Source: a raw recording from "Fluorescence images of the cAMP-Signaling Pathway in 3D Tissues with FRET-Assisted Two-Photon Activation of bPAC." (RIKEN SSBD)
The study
The authors fuse the light-activated adenylyl cyclase bPAC to mTFP1, a two-photon antenna meant to pass energy to bPAC by FRET (2pabPAC), to control cAMP production in chosen cells of 3D tissue. PKA activity is read with the FRET sensor Booster-PKA in MDCK cysts and mouse liver.

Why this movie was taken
It is one of several recordings comparing local two-photon with whole-field one-photon light; controls lack 2pabPAC or carry its Y72L mutant. This live MDCK (dog kidney) cyst carries sensor and 2pabPAC. Left: sensor brightness (grey). Right: smoothed acceptor/donor ratio over the baseline median, shaded by brightness, from blue (0.80) through cyan, green and yellow to red (1.35 or more); higher means more PKA activity. Channel identity is inferred. Each frame averages the 5 central z planes, 2 µm apart; 0.166 µm/pixel. Runs, every 20 s: 5 baseline frames (0-80 s), 20 after local two-photon stimulation (129-509 s), 20 after whole-field light, inferred blue (550-931 s). One black frame marks each pause, when light was presumably given; exact times, doses and targets are unknown. Motion and bleaching are uncorrected, so the ratio may drift slowly.

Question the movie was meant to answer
Does PKA activity change after local two-photon stimulation or whole-field light, and if so, where and when?

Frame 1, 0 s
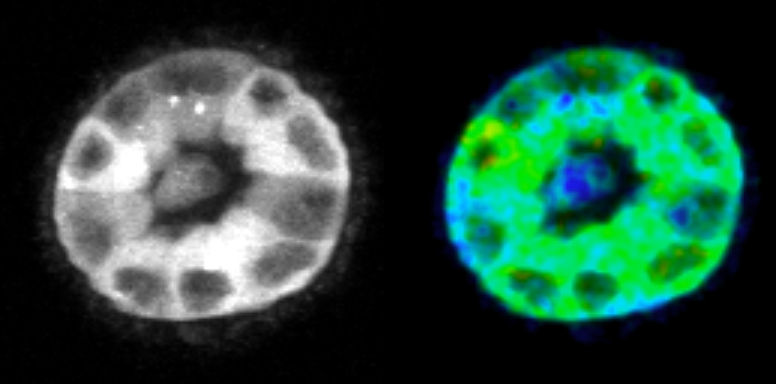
The MDCK cells form a closed, single-layered epithelial cyst, with apical faces turned toward the central lumen and basal faces outward, much like a small kidney tubule in cross-section. About ten cells ring the lumen in this slice, their nuclei lying toward the basal side as dim ovals because the Booster-PKA sensor is mostly cytoplasmic. Sensor brightness differs sharply between neighbours, which reflects expression level rather than PKA activity.

In kidney epithelia, hormones such as vasopressin act through Gs to raise cAMP, which frees PKA's catalytic subunits to phosphorylate channels and other targets until phosphodiesterases and phosphatases reverse the signal. Here 2pabPAC bypasses the receptor and makes cAMP when lit, so the test is whether a locally targeted cell responds alone or shares the signal with its neighbours, and whether whole-field light recruits the entire cyst.

No stimulus has been given yet, and PKA activity sits near baseline through most of the wall. One bright cell already stands about 6% above the rest, across most of its cytoplasm. That could be a slightly higher resting PKA activity, since bPAC in neurons makes enough cAMP in the dark to raise the resting Booster-PKA signal [PMC8522238], or an optical offset. Extremes within dim nuclei are probably noise. The body in the lumen, probably a shed or dying cell, gives a low ratio, but altered sensor or autofluorescence could explain that as well as low PKA activity.

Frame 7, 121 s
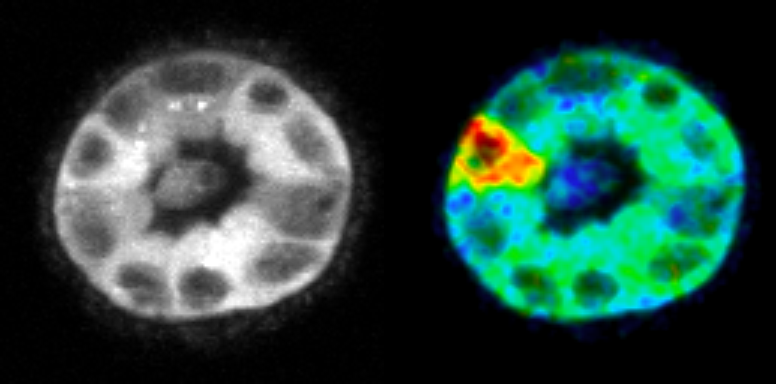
One cell in the wall has switched on PKA strongly while its neighbours stay near baseline. Through the baseline run the cyst was steady apart from an overall decline of about 2%, which is probably drift, because cysts lacking 2pabPAC decline as much. In the first frame after the local two-photon step (about 129 s by the protocol), this cell's ratio has jumped by almost a fifth, from its basal side to its apical tip, and drops sharply at both lateral borders.

This cell was therefore probably the target: 2pabPAC made cAMP there, and PKA phosphorylated the sensor within the roughly 50 s gap. The small lit volume need not match the response, since cAMP and free catalytic subunits diffuse across a cell in seconds. Neighbours may be spared because phosphodiesterases destroy cAMP or few gap junctions pass it, though later spread remains possible. In confluent MDCK sheets, a calcium transient in one cell can release prostaglandin E2 that activates PKA in about a hundred neighbours [PMC10945702]; no such ring appears here. The cell dims by several per cent relative to the wall, as bleaching or stronger FRET from the donor would both do; a reversible rise would argue against bleaching as its cause.

The same cell was already 6-8% above the wall throughout baseline, so the earlier patchiness was partly cell-specific.

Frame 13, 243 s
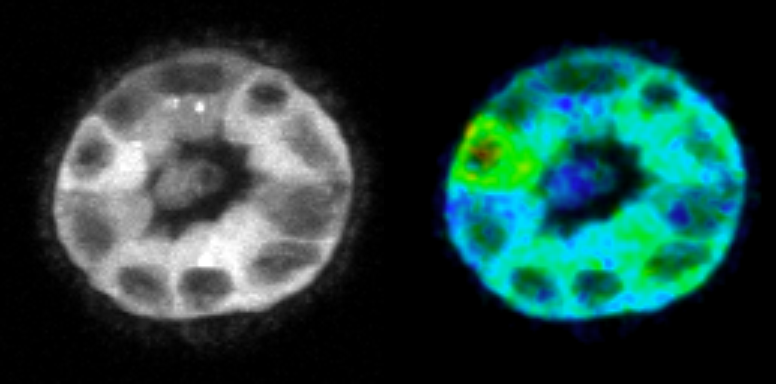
The targeted cell is now switching its PKA signal off. Its excess over the wall falls by about a third in the first minute, by half at roughly 85 s and by two thirds at two minutes, a steady decline with no abrupt drop. This reversal makes permanent donor bleaching an unlikely cause of the earlier rise. In neurons, a brief flash on bPAC gives a cAMP signal that halves in about 10 s, while the PKA sensor response to a related bPAC variant outlasts its cAMP by minutes [PMC8522238]. The slow step here may therefore lie downstream of 2pabPAC: phosphodiesterases probably clear the remaining cAMP, PKA's catalytic subunits are recaptured, and phosphatases strip phosphate from the sensor, so the ratio lags behind cAMP itself.

The neighbours do not rise as this cell declines, and its lateral borders stay sharp. Breakdown inside the cell therefore explains the recovery better than leakage through gap junctions, although a weak leak could go undetected. The whole cyst drifts slightly lower, but far less than this cell falls. Its nuclear region stays patchily higher, which could mean slower dephosphorylation there, or just noise from scarce sensor.

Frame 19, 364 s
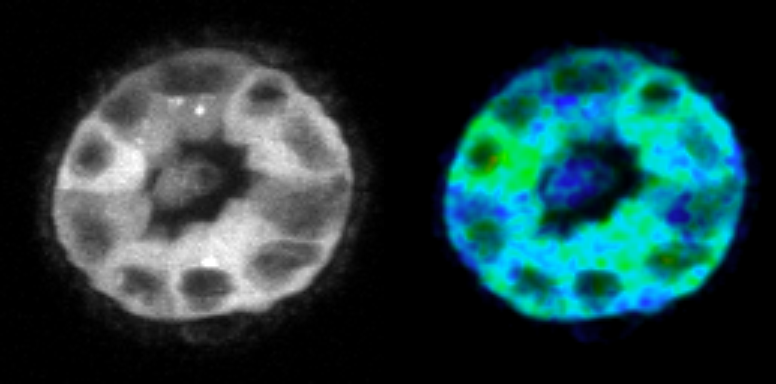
The targeted cell is nearing the end of its recovery, with PKA activity now about 8% above the rest of the wall, close to its 6-8% resting excess. Its excess over rest keeps shrinking by roughly the same fraction each minute as it did earlier, halving about every 70-80 s. The fall looks slower only because less is left, so these two minutes need no separate slow process. A first-order decline of this kind fits phosphodiesterases and phosphatases acting on a shrinking pool, although the ratio cannot tell cAMP breakdown from sensor dephosphorylation. Full return should not bring the cell level with the others, because its ratio was already modestly higher before any light.

The high patches over its nucleus shrink after about 283 s to a small spot at the nuclear edge. This fits a delayed nuclear recovery, but the dim signal there still flickers too much to prove it.

No neighbour shows a transient rise, even four minutes after the first response, which argues further against delayed spread. The rest of the wall only drifts slightly lower.

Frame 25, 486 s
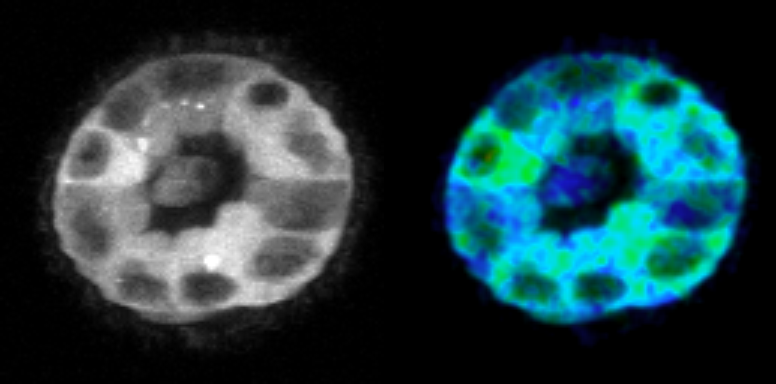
The targeted cell has finished recovering. Its PKA signal now runs 6-7% above the rest of the wall, the same excess it had before stimulation, and from about 430 s it falls only with the decline shared by the wall. cAMP production and breakdown are therefore probably back in balance there. The match with its resting level means that no lasting PKA activation, and no net lasting donor loss, is needed to explain the remaining difference.

The high spot at its nuclear edge fades and returns between about 385 and 486 s. That weakens the case for delayed nuclear recovery, since sparse sensor there simply flickers.

Six minutes after the first response, no neighbour has shown a transient rise. The adjacent cells stay within about 2-3% of the drift seen farther round the wall, a small offset that does not decay with the targeted cell, so any cAMP shared between cells was too little to activate PKA detectably. The mostly quiet wall gives a usable baseline for whole-field light, though the untargeted cells have yet to show that they can respond.

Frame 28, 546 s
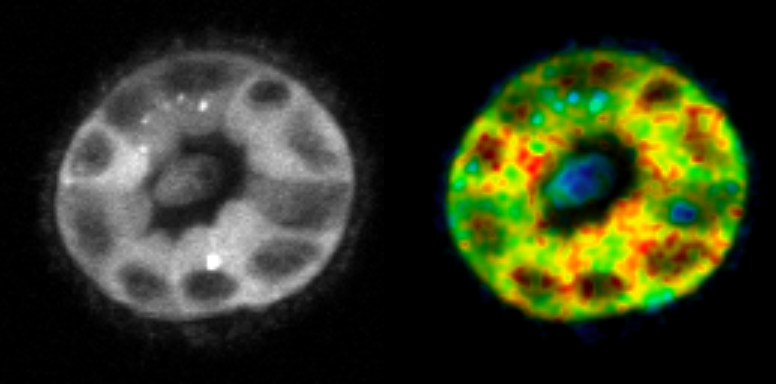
The whole epithelium has now switched on PKA. Up to about 509 s only the targeted cell stood slightly above a quiet wall, but in the first frame after the presumed whole-field light the ratio has risen by about 28% around the lumen. 2pabPAC probably made cAMP in each cell at once, with PKA phosphorylating the sensor within the roughly 40 s gap. The untargeted cells can therefore respond, so their earlier silence reflects confined light and little sharing of cAMP, not a missing pathway.

The targeted cell rises again by about 25%, to nearly the level it reached after local light, so its earlier recovery left the system able to respond.

The response is fairly even. Dim cells, including the one beside the target, end lower mainly because they start lower: most rise by 25-29%, against 28-33% in brighter untargeted cells. The luminal body and the bright apical puncta, both low before light, rise only about half to three quarters as much as the nearby wall. The dark lumen brightens in ratio too, so stray signal from the wall may account for part of this and it does not prove that the body is signalling. Donor bleaching by the light remains possible until the signal reverses, although cysts lacking 2pabPAC show no such jump.

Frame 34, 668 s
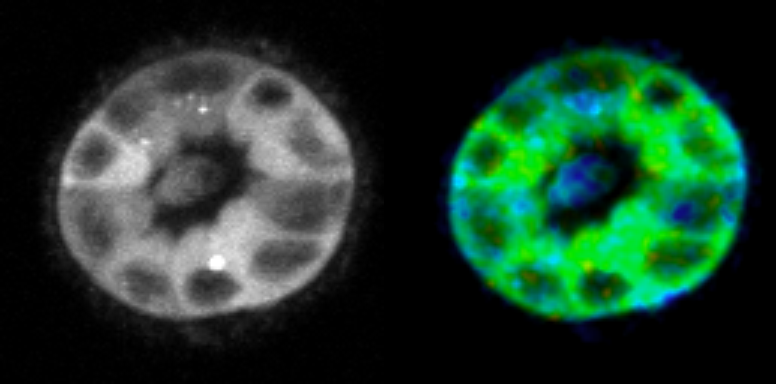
The whole epithelium is now switching PKA off. After one frame of near-constant ratio (550-570 s), PKA activity falls smoothly through the wall, losing half of the rise by about 90 s and roughly 60% by 670 s. This reversal rules out permanent donor bleaching as the main cause of the whole-field rise. The sensor's brightness, which stepped down with the light, also stops its usual decline while the ratio falls, as expected if the donor recovers when FRET relaxes.

The targeted cell takes about as long to halve its signal, roughly 85 s, as it did when it was activated alone. With cAMP raised all round the cyst, there should be little gradient for gap junctions to drain, so each cell probably recovers through its own phosphodiesterases and phosphatases, perhaps helped by cAMP export. This supports the earlier reading that the targeted cell recovered by itself.

The brief hold could mean that PKA or the sensor was near saturation, or that cAMP was still being made, but the unknown light timing prevents a firm comparison. The bright cell that still looks higher at about 627 s is the targeted one, whose resting level was already higher. Dim cells pass through low ratios sooner because they started lower, not because they clear the signal faster, and nuclei show no consistent lag.

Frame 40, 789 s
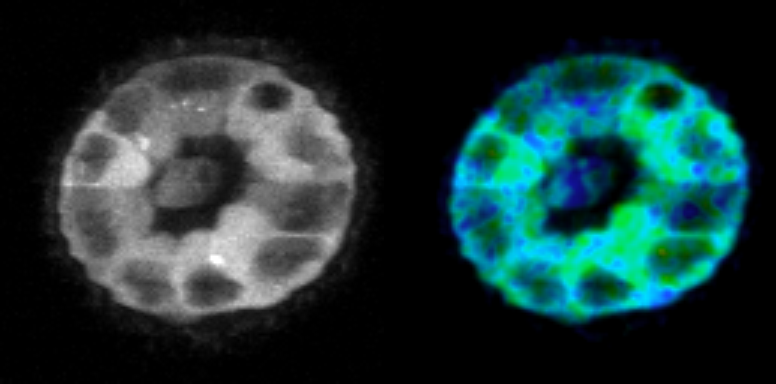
PKA signalling is finishing its shutdown across the cyst. The cytoplasmic ratio keeps falling by a similar fraction each minute, so the remaining response shrinks from about 40% of its peak at 670 s to under 10% at 790 s. Most of the cAMP made by 2pabPAC has probably been degraded, leaving phosphatases to clear the last phosphorylated sensor. The pace resembles recovery after local light, so activating every cell did not visibly slow clearance within each one.

Most cells now sit about 5% below the original baseline but still 2-3% above the level just before whole-field light. The second comparison is the fairer one, because the ratio drifts down by several per cent over the run, as it also does in cysts lacking 2pabPAC. PKA has therefore not dropped below rest; a little activity probably remains.

The targeted cell, about 6% above the wall before both stimuli, is now only 1-2% above it. Its extra resting signal has mostly not returned, whether because resting PKA activity there is lower or because the light changed the sensor's optical balance. Dim cells stay lower, as they were at the start. Raised nuclear patches mostly fade after 688 s, with flicker remaining. The rippled basal outline comes and goes, suggesting scan jitter rather than contraction.

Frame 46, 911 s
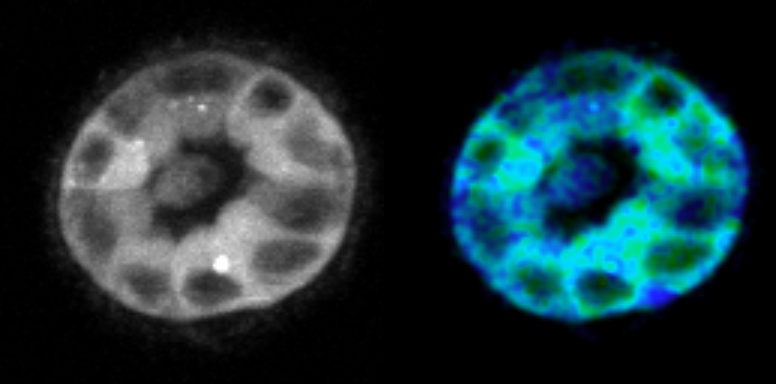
The cyst has settled back to its resting PKA state, about six minutes after whole-field light. The wall's ratio slips by another 2-3% and reaches the level it had just before that light, with flicker but no rebound or renewed activation. cAMP breakdown has therefore probably caught up with synthesis in every cell. The last part of the decline could be residual sensor dephosphorylation, but cysts lacking 2pabPAC drift down by about 1% over three minutes, so drift explains some of it.

Differences between cells are now small. The apical lobe across the lumen fluctuates a few per cent above the wall with no clear trend, much like its excess before whole-field light, so it gives no evidence of unfinished recovery. The targeted cell stays only about 1% above the wall.

A low-ratio patch at the basal edge between two nuclei enlarges from about 870 to 890-911 s. It has waxed and waned at the same place since whole-field light rather than being new. Local PKA loss is possible, but the patch sits at a slight dent in the basal outline, so a small shift of the cyst or a different cell edge entering the averaged planes is at least as likely.

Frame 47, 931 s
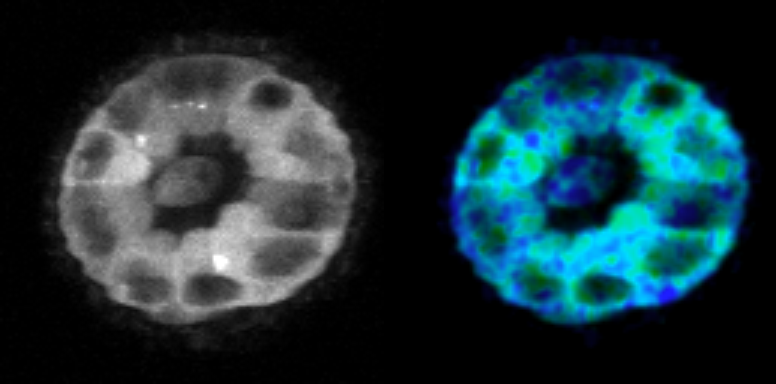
The epithelium stays in its low-PKA state, with only frame-to-frame flicker in the ratio and no cell switching back on. Any remaining cAMP is therefore too little to raise PKA activity detectably.

The low-ratio patch at the basal edge shrinks instead of spreading, while the outline ripples again. That favours a shift in the sampled cell edge over local PKA loss. The punctum on the apical side of the targeted cell looks sharper than a frame ago, with a low ratio. It has been there for several minutes, so this is probably the same vesicle or sensor aggregate moving in the averaged planes, not a change in signalling.

Over the whole movie, local light activated one cell and whole-field light nearly all of them, and both responses faded with a similar half-time of about 1.5 min. This fits cAMP made and cleared largely within each cell. Two cysts lacking 2pabPAC show neither response in the same protocol, which supports 2pabPAC as the source of the cAMP, although light doses are not given and cAMP itself is not measured.

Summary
This MDCK cyst is a closed epithelium whose cells carry the Booster-PKA sensor and 2pabPAC, a light-driven source of cAMP. cAMP frees PKA's catalytic subunits to phosphorylate the sensor, and phosphodiesterases and phosphatases probably reverse the signal. From 0 to 80 s, PKA activity stayed low, with one cell 6-8% above the rest. In the first frame after the local two-photon step (about 129 s), that cell's ratio had risen by almost a fifth. The excess fell by a third in the first minute, by half at about 85 s, and was back to the cell's resting excess by about 430 s. Its neighbours showed no transient rise. In the first frame after presumed whole-field light (about 550 s), the whole wall was up by about 28%, and the previously targeted cell by about 25%. Activity held for one frame, halved in about 90 s, and by 911-931 s matched the level just before that light. The slow decline below the original baseline also occurs in cysts lacking 2pabPAC, so it is probably drift or bleaching. The luminal body rose and fell with the wall at about half its amplitude, perhaps through stray signal. Both responses therefore reversed within minutes, fitting cAMP made and cleared largely within each cell.

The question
Yes, PKA activity changes after both stimuli. Local light raises it in one cell, with sharp lateral borders at about 129 s that are still visible at 243 s. Whole-field light raises it around the whole wall at about 550 s; most dim cells rise by 25-29% and brighter untargeted cells by 28-33%. Both signals then decline over several minutes (129-509 s and 550-931 s). The movie answers where clearly, but when only partly: onset and peak fall in gaps of 40-50 s, and light times and doses are unknown. The intended target is also inferred from the response. Two cysts lacking 2pabPAC show no rise at either step, and here the signal reverses, so 2pabPAC is the likely cause and permanent bleaching is not.

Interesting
1. The active cell's neighbours stayed quiet, yet could respond later. In a companion recording of what looks like the same cyst, local light on three cells raised three separate patches of wall. Gap junctions may pass little cAMP, or phosphodiesterases may destroy it first. There was also no sign of the prostaglandin-driven spread of PKA activation known from MDCK sheets [PMC10945702]. I am confident in the lack of visible spread, to within about 2-3%, but not in the cause. Repeat with a phosphodiesterase inhibitor, a gap-junction blocker and a cAMP sensor.

2. The targeted cell halved its signal in about 85 s whether it was activated alone or with every neighbour. If neighbours drained much of its cAMP, it should recover faster alone, so this points to clearance within the cell. Confidence is moderate, because the peaks fall in unrecorded gaps, doses are unknown and sensor dephosphorylation may set the pace. Compare matched light doses given to one cell or all cells, in random order, with a cAMP sensor.

3. Bright puncta near the apical side had a low ratio before any light and rose less than the cytoplasm around them (about 15-18% against 23%). Others appeared or brightened during the movie, including one above a nucleus from about 230 s whose ratio was not low. The low ones may be lysosomes or aggregates holding poorly working sensor, blurred with responding cytoplasm. Confidence is low on identity and cause, since motion through the planes could reveal them. Test with a lysosome marker, a non-phosphorylatable sensor and unstimulated cysts imaged equally long.

